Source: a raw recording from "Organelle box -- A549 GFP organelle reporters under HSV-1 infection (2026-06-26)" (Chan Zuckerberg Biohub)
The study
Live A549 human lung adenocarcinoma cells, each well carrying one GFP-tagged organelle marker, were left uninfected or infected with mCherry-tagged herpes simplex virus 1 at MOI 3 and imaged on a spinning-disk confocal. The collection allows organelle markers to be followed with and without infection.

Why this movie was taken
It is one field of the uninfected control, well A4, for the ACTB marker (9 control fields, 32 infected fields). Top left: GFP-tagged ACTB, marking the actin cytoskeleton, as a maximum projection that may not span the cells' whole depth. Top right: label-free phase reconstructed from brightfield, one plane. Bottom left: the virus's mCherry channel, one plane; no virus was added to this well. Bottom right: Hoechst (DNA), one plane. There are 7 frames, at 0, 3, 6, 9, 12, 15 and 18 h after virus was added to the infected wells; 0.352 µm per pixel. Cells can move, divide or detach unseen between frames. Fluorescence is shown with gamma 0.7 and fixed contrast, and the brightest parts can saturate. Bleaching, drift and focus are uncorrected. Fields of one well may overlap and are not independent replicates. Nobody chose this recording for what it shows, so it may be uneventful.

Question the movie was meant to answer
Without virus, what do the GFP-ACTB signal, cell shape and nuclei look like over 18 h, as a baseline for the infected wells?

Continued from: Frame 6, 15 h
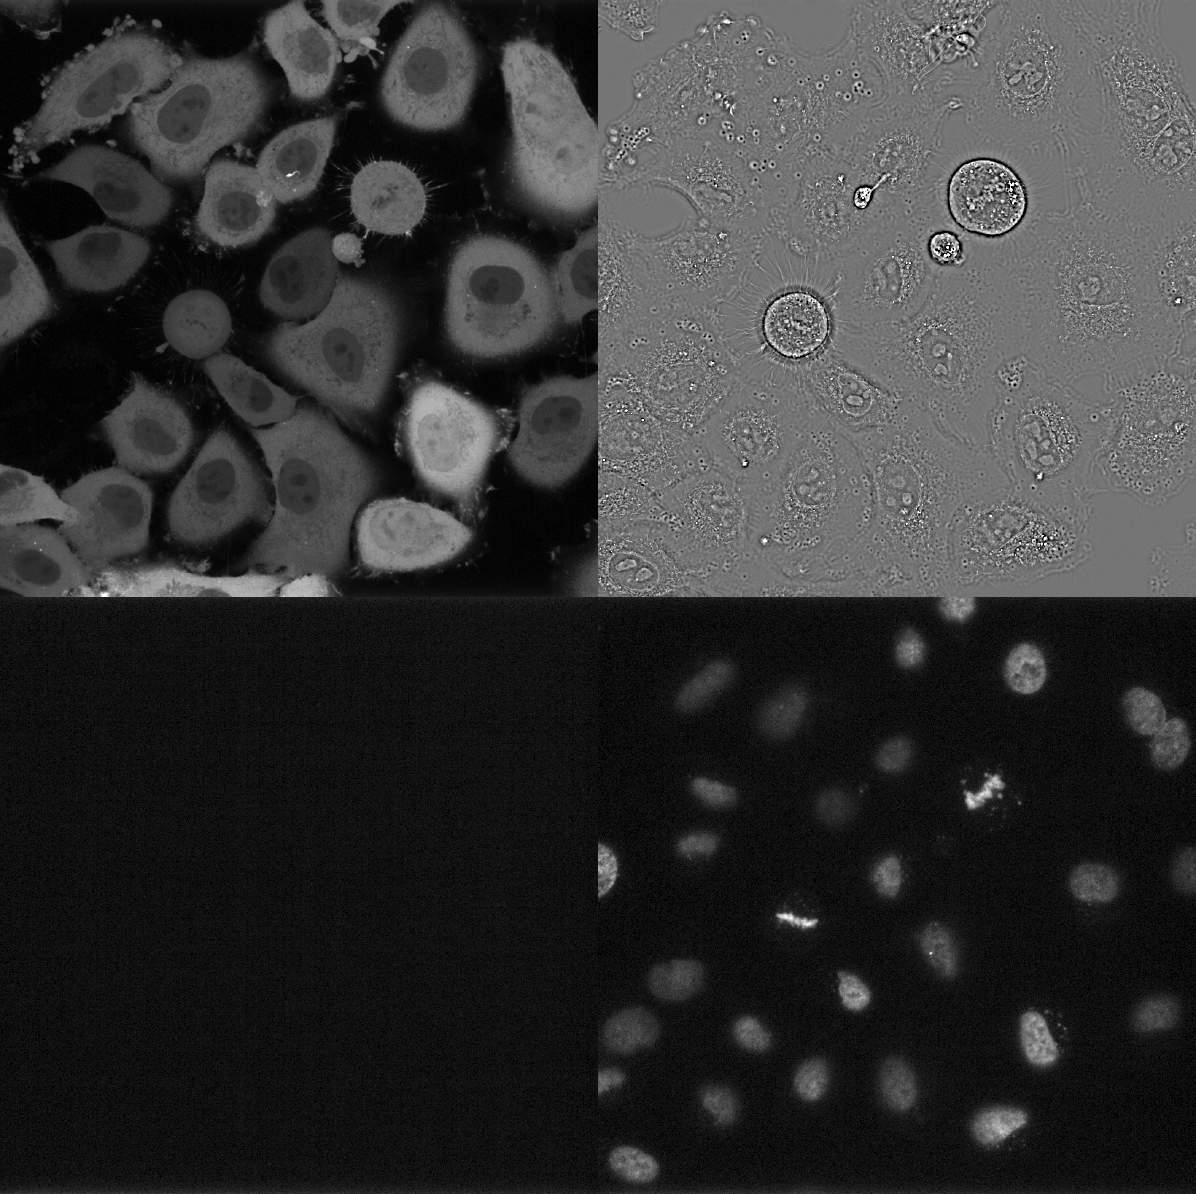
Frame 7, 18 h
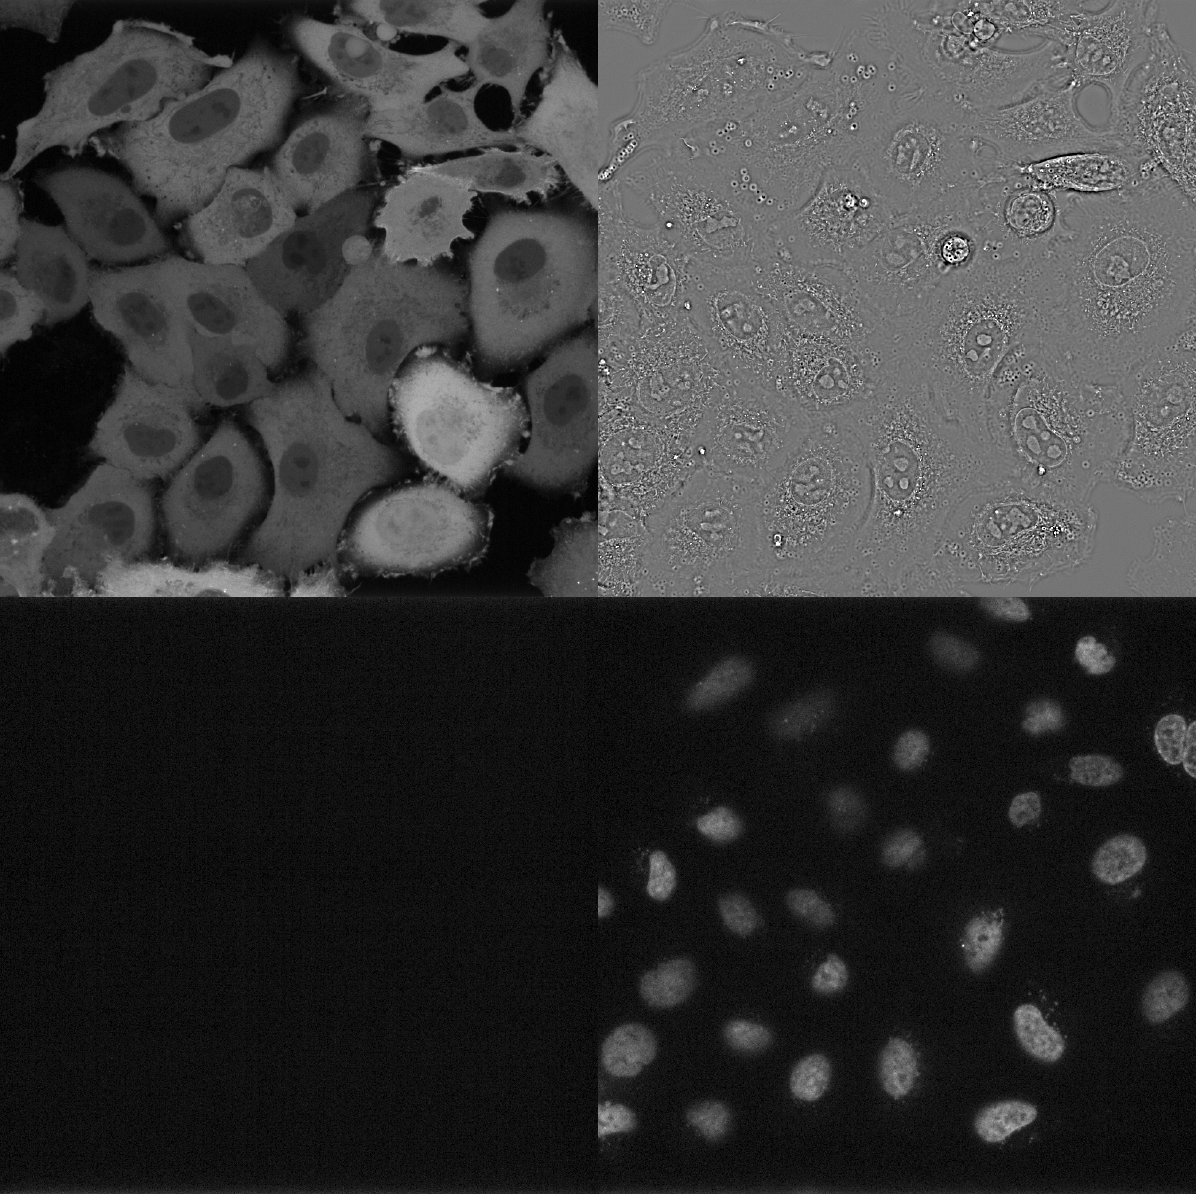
Both mitoses caught at 15 h are complete, and the uninfected culture is closing towards a sheet. The metaphase cell is replaced by two flat neighbours with similar-sized nuclei that again exclude much of the GFP-ACTB.

The formerly binucleate central cell appears to have made two daughters, each with one visible nucleus, so its bent chromosome mass did not prevent division. They are still respreading: both are thick in phase around the nucleus, and actin-rich ragged margins ring one while the other is elongated. Their nuclei differ in size, which could reflect unequal segregation or the single Hoechst plane; ploidy cannot be read here. A third cell near the top, large and coarse-nucleated at 15 h, has probably divided too.

The two GFP-bright daughters have spread further, weakening the early-death idea, though one keeps an indented nucleus. Neighbours now touch along more of their edges, through spreading and division. Without virus, then, mitotic rounding is transient and followed by respreading, whereas a small, granular body with no nucleus has stayed compact beside the dividing cells since 0 h and is probably dead. GFP-ACTB stays largely diffuse, and mCherry remains blank through 18 h.

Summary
A549 cells keep exchanging actin between soluble monomer and filaments: they use filaments to spread, crawl and hold the cortex, then rebuild them to round up, divide and respread. GFP-ACTB was mostly diffuse throughout, with filaments clearest in edge ruffles and spikes and, in a few cells such as the GFP-bright one at 6 h, inside the cell body.

A bridged pair at 0 h had separated and was spreading by 3 h. A prometaphase sphere at 6 h had become two spread cells by 9 h. The GFP-bright cell turned its long process into a broad arm (6–9 h), divided by 12 h, and its daughters respread (15–18 h). Divisions clustered between 12 and 15 h. At 15 h one rounded cell held a metaphase plate and the central binucleate cell was in mitosis; both had divided by 18 h. Visible nuclei rose from about 20 to 31, mostly through division, though migration across the field edge contributes. The cells approached a sheet, with gaps remaining.

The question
This field answers the question partly. Without virus, GFP-ACTB stays mainly diffuse and weaker over most nuclei, cells are flat and motile, and nuclei are mostly smooth ovals (0, 9 and 18 h). The mCherry channel stays blank. Rounding, condensed DNA and loss of the nuclear outline do occur in mitosis. Chromosomes re-form nuclei by the next frame and the cells respread (6 to 9 h), although the daughters of the binucleate cell were still thick at 18 h. A few granular bodies without visible nuclei look dead or dying: two beside the central binucleate cell from 0 h, and a larger one near the top that collapsed by 12 h and fragmented by 15 h. Infected wells should therefore be judged on rounding of nucleated cells that persists without condensed chromosomes or respreading. The limits are one field, 3 h gaps, little view of stress fibres, expression that differs between cells, and no infected comparison here.

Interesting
1. The central binucleate cell entered mitosis with one bent chromosome mass (15 h) and apparently left two mononucleate daughters (18 h), whereas another binucleate cell near the upper right edge kept both nuclei to 18 h. In human bronchial epithelial cells, binucleate intermediates can divide in a bipolar or multipolar way (PMC5355243); others may arrest or cycle slowly. Moderately sure of the division, unsure of ploidy. Test: faster imaging with labelled histone and centrosomes, then chromosome counts.

2. Nuclear exclusion of GFP-ACTB differs between cells, and expression level does not explain it. The GFP-bright cell, its daughters and the upper right binucleate cell had about as much signal over the nucleus as beside it, while the similarly bright central binucleate cell had about a third as much. In another control field of this well most of the brightest cells excluded it strongly, and here some dim cells excluded it poorly. Cells may differ in nuclear actin transport, or in the cytoplasm projected over the nucleus. Sure of the difference, unsure of the cause. Test: single z-sections on raw intensities, with nuclear actin probes.

3. Small Hoechst specks lie beside several nuclei and around the mitotic chromosomes at 15 h. They could be mitochondrial DNA, dye in lysosomes, micronuclei or mycoplasma. Sure they exist, unsure what they are. Test: co-stain for mitochondria, lysosomes and lamin, and run mycoplasma PCR.

